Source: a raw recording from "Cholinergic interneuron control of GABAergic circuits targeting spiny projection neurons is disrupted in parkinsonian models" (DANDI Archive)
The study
The authors ask how cholinergic interneurons, which release acetylcholine, influence GABAergic interneurons and spiny projection neurons in the mouse striatum, comparing healthy mice with Parkinson's models.

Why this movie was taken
It is one of many repeated trials collected to measure electrically evoked acetylcholine release in control and model mice; it was not chosen for what it shows. This is a control male C57BL/6 mouse (mouse 3, slice 2, field 4, trial 1), in a live 280 µm sagittal slice. Two-photon imaging (920 nm) of GRAB-ACh3.0, a membrane sensor that brightens when it binds extracellular acetylcholine. Left: fluorescence, fixed contrast. Right: dF/F against the 3 s before the pulse, -20% (black) to +150% (white). The field is a disc 50 µm across; black corners and central dot are unscanned. Clip 0 to 8.58 s, 168 frames, about 51 ms apart. One electrical pulse is logged at 4.95 s, from a bipolar electrode outside the field. Frames are smoothed over time and space; fine flicker is photon noise; motion and bleaching are uncorrected. Dark areas are not identified by the record, and the picture may be rotated or mirrored.

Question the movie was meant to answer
Does extracellular acetylcholine signal change around a single electrical pulse in control striatum, and if so when, where and for how long?

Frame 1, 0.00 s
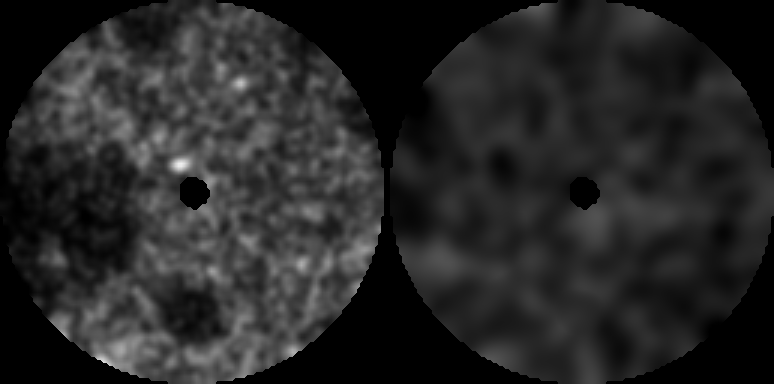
Striatal cholinergic interneurons are only about 1–2% of the neurons here, but their branching axons reach nearly all of the neuropil. In slices they usually fire spontaneously, so extracellular acetylcholine reflects a balance between release and removal. Close to a release site diffusion probably ends the signal within milliseconds, while acetylcholinesterase limits how much builds up farther away (modelled in PMC8878708). Acetylcholine acts on muscarinic receptors of spiny projection neurons and on nicotinic receptors of some GABAergic interneurons and of dopamine axons. GRAB-ACh3.0, built on a muscarinic receptor, brightens when it binds acetylcholine, but it reports release more slowly than the transmitter itself comes and goes. The pulse at 4.95 s should excite cholinergic axons directly, and perhaps also through other fibres, testing how much they release together and how quickly the signal clears.

For now the tissue is at rest. Sensor-bearing membrane fills the field as a fine mesh, as expected of packed dendrites and axons. The dark areas hold little sensor signal: one about 7–8 µm across, a larger one at least 17 by 22 µm and cut off by the rim, and smaller ones at the rim; they may be cell bodies, fibre bundles or vessels. The dF/F map lies about 4% above its reference with faint patches that look like noise, so no organised release is visible. A steady background level of acetylcholine could still be present, because dF/F hides any constant tone.

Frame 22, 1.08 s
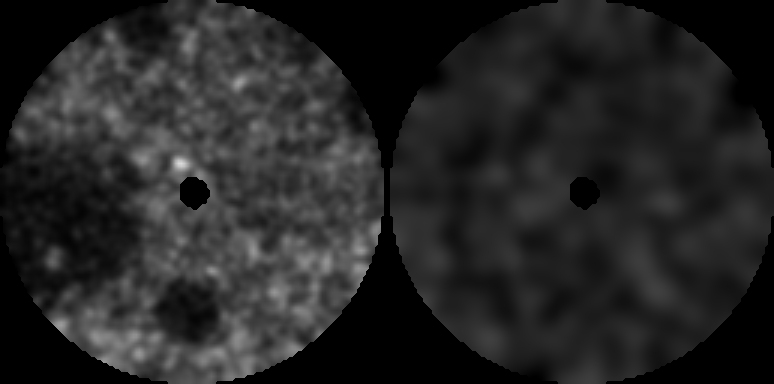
The cholinergic axons show no coordinated release in this first second: the faint dF/F patches appear in new places from one moment to the next rather than rising and fading at a fixed site, as photon noise does. GRAB-ACh3.0 across the whole neuropil sits a few percent above its later reference, near 4–6% at first and about 2% by 1.08 s. So slow and uniform a decline is probably the sensor bleaching as scanning begins, although a small fall in background acetylcholine would look the same. Interneurons that fire spontaneously would be expected to release small, unsynchronised amounts, which are probably too brief and local to stand out here, although the movie cannot tell this from silent axons.

The small bright spot near the centre persists with little matching dF/F change, so it is probably a patch of dense sensor, perhaps membrane or an internal store, rather than a release site. The dark areas also keep their shape and place, so the tissue is holding still enough for a later rise to be read as a change in acetylcholine rather than movement.

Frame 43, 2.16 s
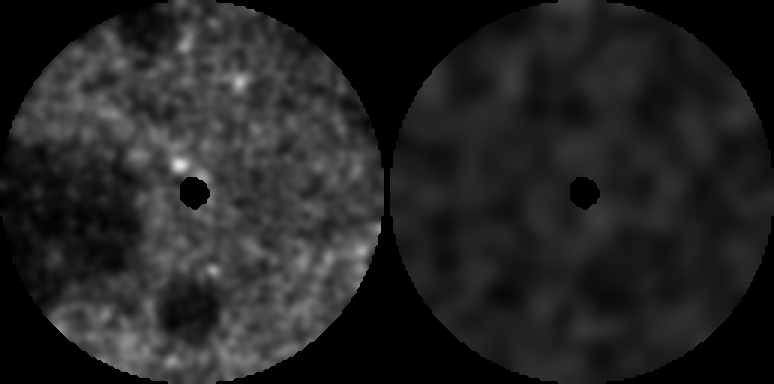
The striatal tissue stays at rest, with no organised change in extracellular acetylcholine: no dF/F patch keeps its place or grows from one moment to the next. The dF/F reference covers only about 1.95–4.95 s, so most of this interval lies before it and can be compared with it. The neuropil signal continues a slow, field-wide decline, from roughly 2–3% above that reference at 1.1 s to about 1% at 2.2 s. Other control slices in this study lose signal in the same way from the start of scanning, so the sensor is probably bleaching; a slow fall in background acetylcholine cannot be excluded.

Cholinergic interneurons in slices typically fire a few spikes per second, so two seconds would probably include several from each active cell. If these axons are firing, their spikes are apparently not synchronised enough to lift the whole field together, which leaves a quiet background for the pulse. The compact bright spots in the neuropil persist at fixed sites, which supports dense sensor rather than repeated release.

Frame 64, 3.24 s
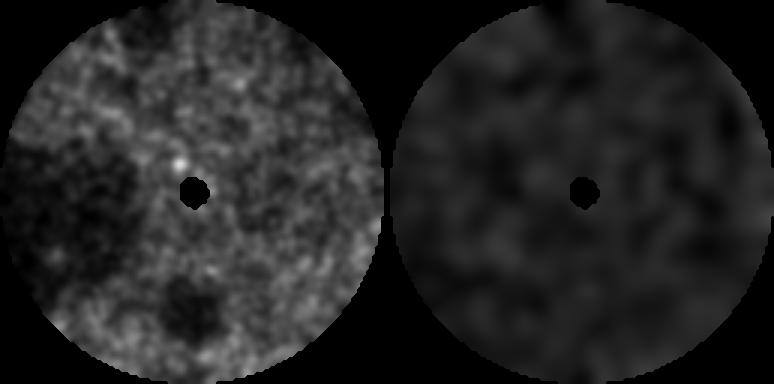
The striatal neuropil remains at rest, with no sustained or spreading rise in extracellular acetylcholine. A slightly higher patch of GRAB-ACh3.0 signal below the centre around 2.9–3.1 s is no larger than the surrounding flicker and is gone by 3.24 s, so it cannot be called a release event. This interval lies inside the reference period, so its average dF/F must sit close to zero. The more useful evidence is that no region departs from that average together, as it would if many cholinergic axons fired at once.

A single axon's release could still be hidden, because its transmitter probably reaches few sensors before cholinesterase removes it. One earlier point needs softening: the bright spot near the centre persists clearly, but the fainter ones vary with the noise, so their steadiness is weak evidence for dense sensor.

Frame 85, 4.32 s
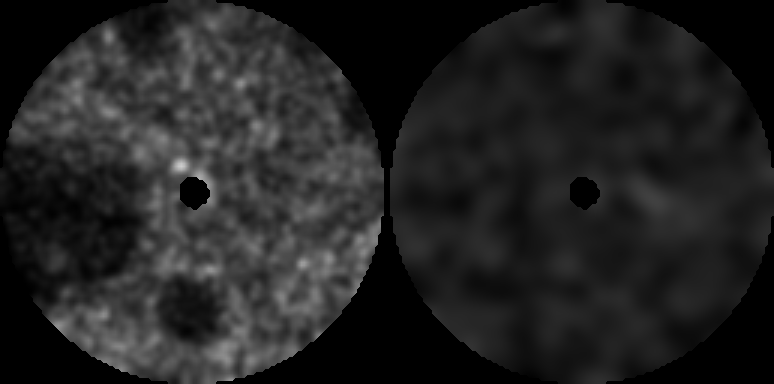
The striatal neuropil is still at rest, 0.6 s before the pulse, with no coordinated acetylcholine release. The small GRAB-ACh3.0 streak beside the centre at 4.32 s is absent at 4.11 s and no stronger than patches that came and went elsewhere, so it can't be told from noise. One of those, at 3.39 s, lay inside the large dark area, where so little sensor signal makes dF/F noisier and a release reading less likely.

A few fainter spots, including one inside that dark area, do recur at the same sites through most of this second, so my last note undersold them. They are probably real structures, such as sensor-bearing processes or autofluorescent granules, without a matching sustained dF/F rise.

The cholinergic axons therefore meet the pulse from a flat baseline. A release that recruits many of them should stand out as a rise shared across the neuropil, unlike these isolated patches.

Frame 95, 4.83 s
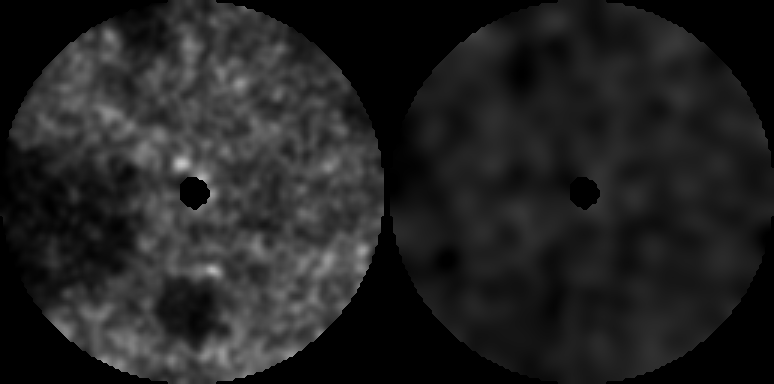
The striatal neuropil reaches the pulse, now about 0.12 s away, still at rest: GRAB-ACh3.0 shows no rise shared across the field, and the dF/F patches keep shifting place. The streak beside the centre fades after 4.32 s into faint, changing patches no stronger than the rest, which supports reading it as noise. No broad release by cholinergic axons stands out just before the pulse, so a synchronous rise after it would be hard to blame on spontaneous activity already under way. Because the frames are smoothed over time, though, a fast rise could seem to begin slightly before 4.95 s.

The bright spots near the centre and at the edge of the smaller dark area hold their places, and a faint brighter band leads from the neuropil toward the central spot. It is possibly a sensor-bearing dendrite or axon, but without a matching sustained dF/F rise it reflects structure rather than release.

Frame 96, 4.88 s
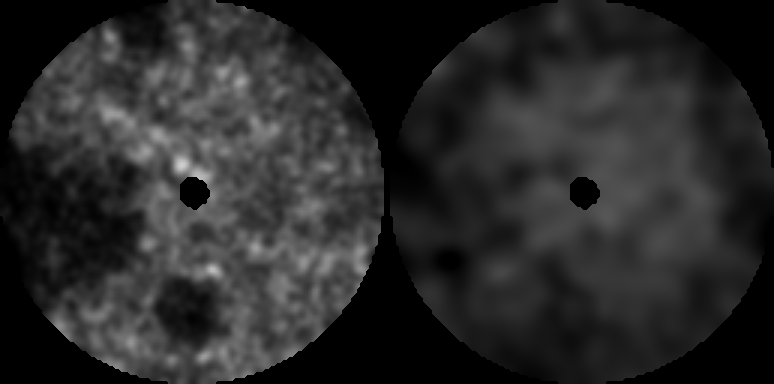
Acetylcholine is probably starting to rise together across much of the neuropil, as GRAB-ACh3.0 brightens over a broad central area to about 20% above baseline. Earlier patches were small and scattered, whereas this change is shared by many sites at once, as expected if many cholinergic axons release together.

The rise seems to begin about 0.07 s before the logged pulse. Each displayed frame borrows a quarter of its light from the frame after it, which is the likeliest reason, so this is probably the leading edge of the evoked response. A spontaneous synchronous release cannot be excluded from one frame.

The neuropil near the rim has not risen at all, and the large dark area hardly has. Because the brighter zone is round and centred on the unscanned dot, it may reflect a spiral scan that samples the rim early and the centre late in each pass, so it should not be read as acetylcholine spreading outward from a central source. The dark areas move by less than 0.1 µm, far too little to imitate this rise.

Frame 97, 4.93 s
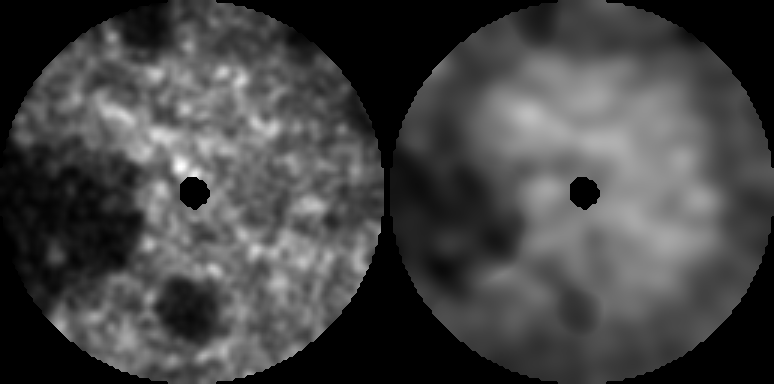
The cholinergic axons are now releasing acetylcholine together, and extracellular levels are climbing steeply: within one frame GRAB-ACh3.0 goes from about 22% to 70% above baseline in the central neuropil, and the sensor-bearing mesh itself brightens. So large and shared a rise, straddling the logged pulse once temporal smoothing is allowed for, makes the spontaneous event I left open much less likely. The pulse probably drives many axons at once, so that release briefly outpaces removal.

The neuropil near the rim also rises, but only from baseline to about 23%. The same round gradient persists, so scan order remains a likelier reason than weaker release there. Most of the large dark area stays near baseline, which fits a response carried by sensor-bearing membrane, although the map also damps dim areas; the smaller one rises modestly, perhaps from neighbouring light blurred into it. Slightly brighter patches within the neuropil could be sites of denser release, but one frame cannot separate them from noise.

The tissue also jumps sideways by about 0.2–0.3 µm in this frame. That is too small to make the shared rise, but it could disturb the signal at edges and fine processes.

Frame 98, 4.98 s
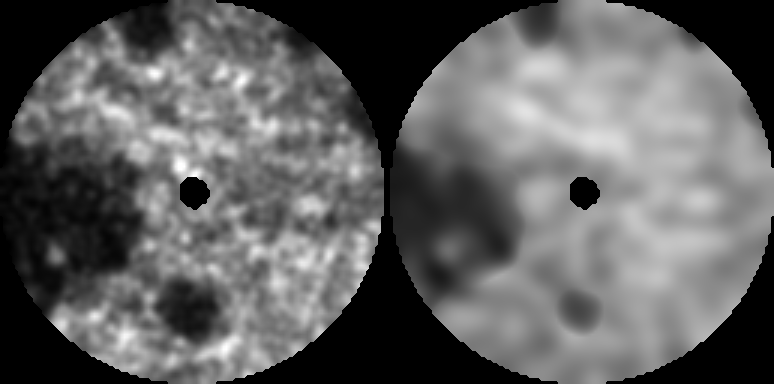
Acetylcholine is now high throughout the neuropil, and the response has become more uniform: GRAB-ACh3.0 near the rim jumps from about 23% to 73% above baseline, while the central neuropil gains less, reaching about 90%. The rim catching up by 50 points within a single frame supports scan order as the cause of the round gradient: the rim was probably sampled just before the pulse in the pass that contained it, and the centre just after. It also suggests that axons across the whole 50 µm field were recruited together. The slower central gain may mean that release is ending and the sensor is nearing its peak, although temporal smoothing also flattens the rise.

A band above the centre and a spot to one side of it stay brighter than their surroundings in both frames, at perhaps 120%. They could be sites of denser release or better-responding membrane, but smoothing makes neighbouring frames partly repeat each other.

The large dark area stays low, near 15% on a map that damps dim areas, except at its small recurring spot, which now brightens to about 50%; if that lasts, a sensor-bearing process becomes likelier than an autofluorescent granule.

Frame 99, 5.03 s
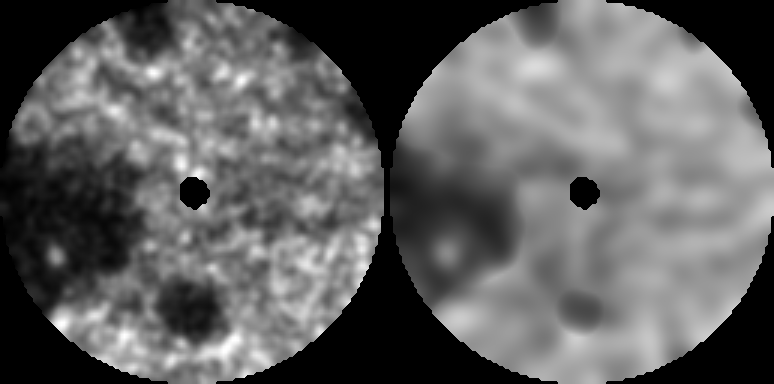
Extracellular acetylcholine appears to be passing its peak: GRAB-ACh3.0 in the central neuropil slips from about 90% to 73% above baseline, while the neuropil near the rim still climbs, from about 73% to 88%. The gradient has reversed, with the centre now leading the fall as it led the rise. Scan order predicts this, because the rim is sampled earlier in each pass, so it is no evidence of faster clearance in the centre. Release from the single volley has probably ended, leaving diffusion and cholinesterase to remove the transmitter; the sensor probably lags behind, since acetylcholine must also unbind from it.

The band above the centre dims to about 100%, weakening its reading as a lasting site of denser release, whereas the spot beside it stays near 120%. The small spot inside the large dark area brightens further, to about 65–70%, while its surroundings stay low, which favours a sensor-bearing process over an autofluorescent granule. One frame of decline is only a tentative turn.

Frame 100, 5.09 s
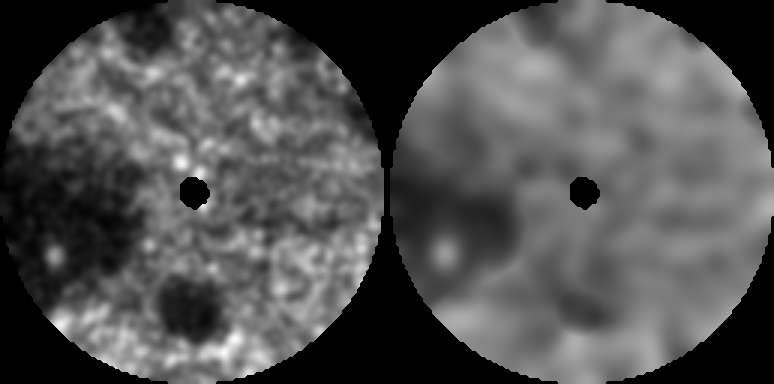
Extracellular acetylcholine is now being cleared across the whole neuropil: GRAB-ACh3.0 falls to about 55% above baseline centrally and 68% near the rim, confirming the turn that was tentative a frame ago. The rim now joins the fall after climbing in the last frame, as scan order predicts, so clearance looks similar across the field. This loss of roughly 20 points in one frame is slower than the steepest rise of about 50, which fits a brief synchronous release followed by removal of the transmitter while the sensor unbinds more slowly. The fall therefore probably underestimates how fast acetylcholine itself disappears.

The spot beside the band above the centre drops to about 95% and the band to 75–80%, each losing about a quarter like the rest of the neuropil, so both now look like larger responses rather than prolonged release. The small spot in the large dark area still rises, to about 75–80%, while the neuropil falls; neuropil at the same distance from the centre peaked a frame earlier. It may be a process with slower local clearance, but its dim surroundings make its dF/F noisy.

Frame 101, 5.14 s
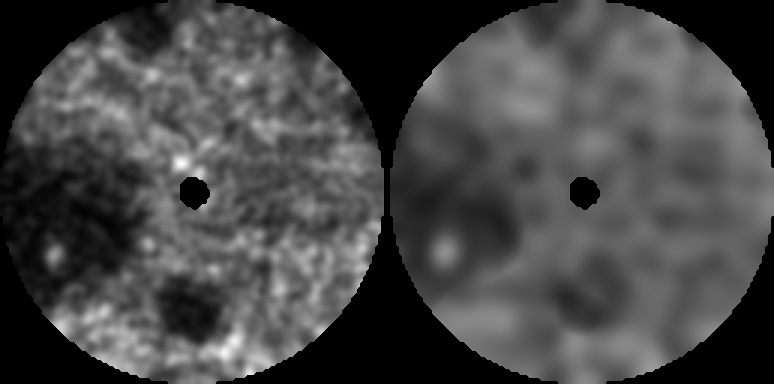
Extracellular acetylcholine keeps falling throughout the neuropil, with GRAB-ACh3.0 now down to about 43% above baseline centrally and 50% near the rim. The central neuropil has lost roughly half its peak signal in about 0.15 s, and its latest step, about 12 points, is smaller than the previous 18. A slowing fall is what a single volley should leave: the transmitter is removed and the sensor empties in proportion to what remains bound. No region rises again, so a second synchronous release is not evident, although small continuing release could hide beneath the decay.

The band above the centre still exceeds its surroundings, at perhaps 65–70%, but falls with them, so it probably had a larger response rather than longer release. The small spot in the large dark area has only just begun to fall, to about 70%. Its later decay is now more noticeable, yet temporal smoothing and its dim baseline still prevent a firm reading.

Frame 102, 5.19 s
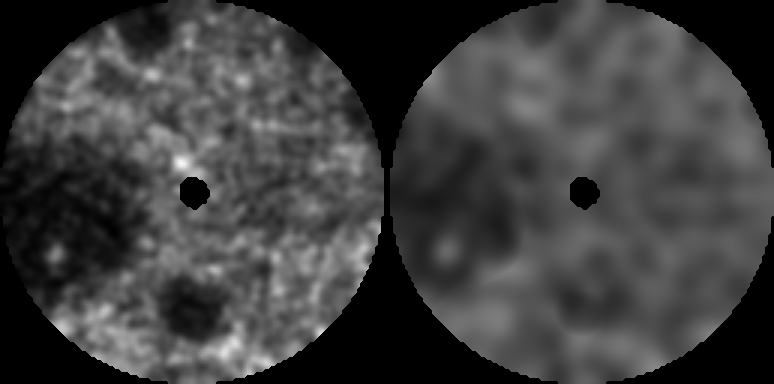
Acetylcholine signal keeps draining from the whole neuropil, with GRAB-ACh3.0 down to about 33% above baseline centrally and 39% near the rim. The last central steps, roughly 55 to 43 to 33%, each remove a little over a fifth of what was left. That near-constant fraction is what passive unloading of the sensor would give, with little new release topping it up. Cholinesterase probably sets part of this pace, since inhibiting it lengthens evoked GRAB-ACh3.0 signals in striatal slices (PMC13449880). Free transmitter has probably fallen further than the sensor shows, so nicotinic receptors on nearby interneurons may have seen a much briefer pulse. In other work, muscarinic autoreceptors on cholinergic axons restrain further release; this frame cannot test that here.

The band above the centre still leads, at about 50–60%, but keeps falling with its surroundings. The small spot in the large dark area now drops sharply, from about 70% to 45%, so it looks more delayed than sustained. Scan order does not explain that delay, because neuropil at the same distance from the centre peaked earlier; noise at a dim site still could.

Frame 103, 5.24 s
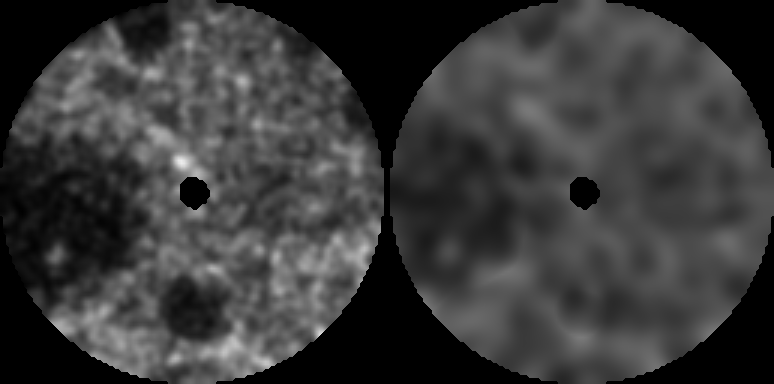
Acetylcholine signal continues to drain from the neuropil, but the steps are shrinking: about 0.3 s after the pulse, GRAB-ACh3.0 sits roughly 27% above baseline centrally and 32% near the rim, under a third of its central peak. The centre has again lost about a fifth of what remained, still consistent with the sensor unloading passively and with no visible second release.

The fall leaves an uneven remainder. A patch beside the centre has dropped to perhaps 15–20%, but differences this small are close to noise, so they do not show faster local clearance. The band above the centre is down to about 40–50% and now partly overlaps the brighter strand leading to the central spot. That strand may therefore be a sensor-bearing process that responded, so my earlier reading of it as structure alone was probably too narrow. The small spot in the large dark area falls again, to about 30%, close to the neuropil.

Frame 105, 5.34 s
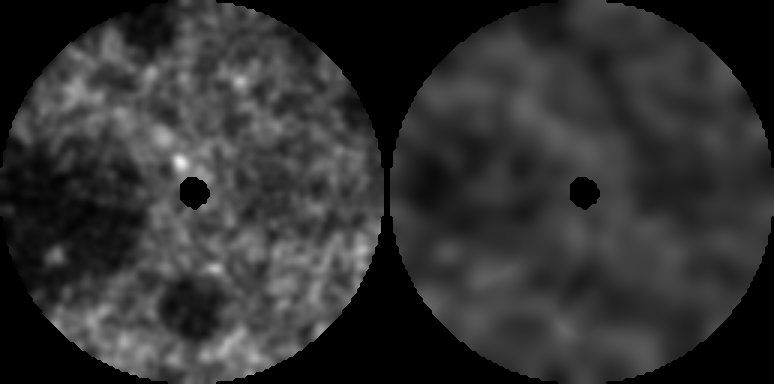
Extracellular acetylcholine is nearing its resting level about 0.4 s after the pulse, and the shared response is breaking up: GRAB-ACh3.0 averages about 18% above baseline across the neuropil, with no consistent centre-to-rim difference left. The large dark area, which stood out because it responded little, now differs less from the neuropil in dF/F. That is expected as the sensor-bearing membrane loses its signal, and with no new rise it still fits one evoked release followed by clearance. The small remainder may be acetylcholine still bound to sensor, or slight continuing release.

The patch beside the centre has widened and fallen to roughly 5% or less, while a strip nearer the centre stays near 25%. Its persistence makes it less easily dismissed as noise than I suggested, although smoothing links these frames; that neuropil may have started to clear sooner. The band above the centre has slowed in its fall, staying near 40% along the strand, and the small spot in the large dark area holds at about 30%, so both now outlast the neuropil. The strand's central spot persists, as a fixed structure would.

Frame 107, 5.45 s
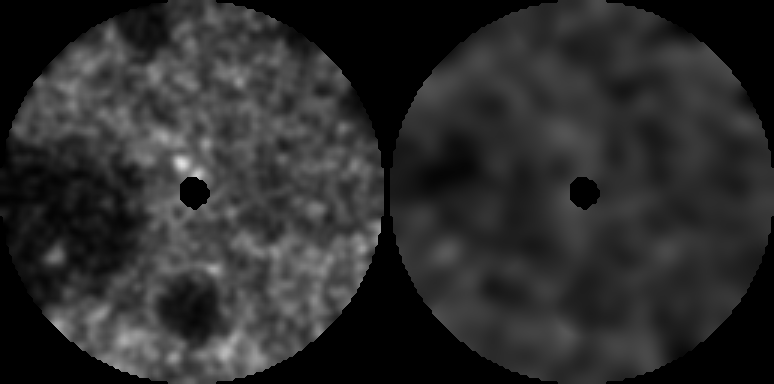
Extracellular acetylcholine is almost back to its resting level about 0.5 s after the pulse. GRAB-ACh3.0 now averages about 12% above baseline in the neuropil, and the last steps are only a few points each. The fall continues without a rebound, so neither a second synchronous release nor a broad dip below the resting tone is visible. The remaining tail is probably sensor still unloading, though slight continuing release would look similar.

The neuropil beside the centre stands apart much less, because its surroundings have come down close to its level. It may have reached baseline a little earlier, but differences this size are now within noise. The band above the centre has shrunk to a patch still near 30–35%, and the small spot in the large dark area stays near 35%; neither has followed the neuropil down. A deeper low along the upper edge of that dark area is unlikely to mean reduced acetylcholine: the tissue remains displaced by about 0.2–0.3 µm since the pulse, which carries the dark area's edge over sites that were brighter before.

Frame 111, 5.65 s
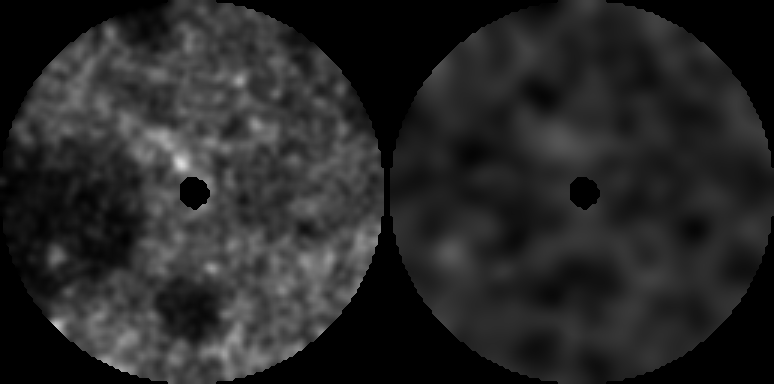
Extracellular acetylcholine has essentially returned to its resting level about 0.7 s after the pulse. GRAB-ACh3.0 averages about 5% above baseline in the neuropil, falling about 7 points over the last 0.2 s, and patches slightly above and below baseline are again mixed across the field as they were at rest. Nearly all the evoked transmitter has therefore probably been cleared, and neither a second synchronous release nor a field-wide dip below tone is visible. A brief brightening beside the unscanned centre around 5.50 s is gone by 5.60 s, so it counts as flicker.

The patch above the centre has not kept fading: it has held near 30–35% along the bright strand since about 5.45 s, and the small spot in the large dark area has held near 35% since about 5.3 s. This weakens my reading of a larger response without longer release. Slow local clearance or continuing release is possible. The tissue is still displaced by about 0.2 µm, however; a sideways shift of that size would change these sites by only a few percent, but a change of focus that came with it could do more.

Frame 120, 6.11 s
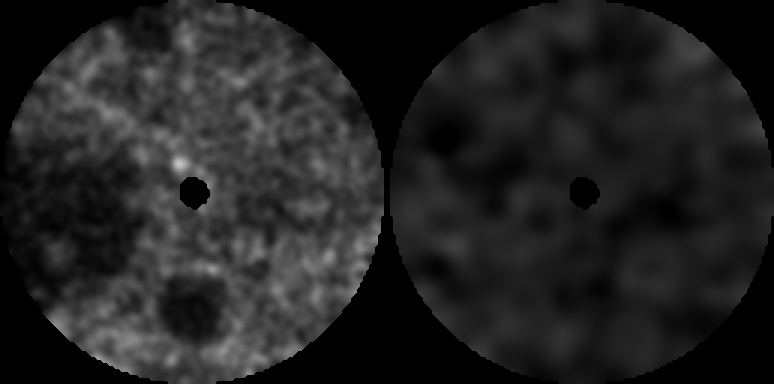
Extracellular acetylcholine is back at its resting level by about 0.8 s after the pulse and stays there to nearly 1.2 s. GRAB-ACh3.0 now averages within about 2–3 points of baseline across the neuropil, with only shifting flicker and no second synchronous release. In other work, cholinergic interneurons often pause after a synchronous burst of activity, which can lower tone. No clear field-wide dip appears here: the mean at 6.11 s is about 2% low, no more than noise and continued bleaching could produce.

The patch above the centre drops abruptly, from about 33% at 5.65 s to 10% at 5.75 s and near baseline by 5.86 s, and only flickers afterwards. The small spot in the large dark area fades over the same interval. Two separate sites holding and then falling together is hard to explain by slow local clearance, so movement or noise is likelier. The strand remains visible without a sustained dF/F rise, as a sensor-bearing process at rest would. A low recurs along that dark area's upper margin. The tissue is still displaced by about 0.2 µm, which would produce a low along that margin, so this explains it better than reduced acetylcholine.

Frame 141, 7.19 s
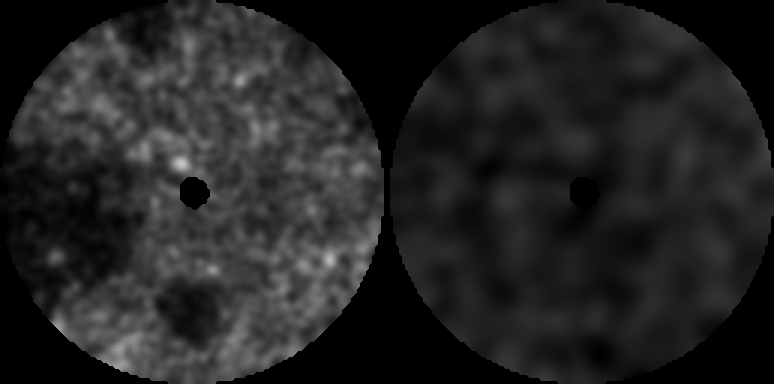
The striatal neuropil stays at rest to about 2.2 s after the pulse, with GRAB-ACh3.0 within a few points of its pre-pulse baseline and no second field-wide rise. The single volley therefore left no visible lasting change in extracellular acetylcholine. Ongoing release and removal have probably returned to their earlier balance, although dF/F cannot show how much tone that balance maintains. The field averages about 1% below the reference, no more than the bleaching seen before the pulse would leave; a brief pause in cholinergic firing could still be too small to see.

A brightening of the neuropil at the rim below the large dark area, around 6.6–6.7 s, is gone by 6.9 s and counts as flicker. Lows recur in and around the smaller dark area but shift position, so its dim baseline or slight movement explains them better than lost acetylcholine; the tissue is easing back but is still about 0.15 µm from its place before the pulse. The strand now breaks into patches while its central spot persists, so its continuity is less certain than I implied; noise or a small focus shift could explain this.

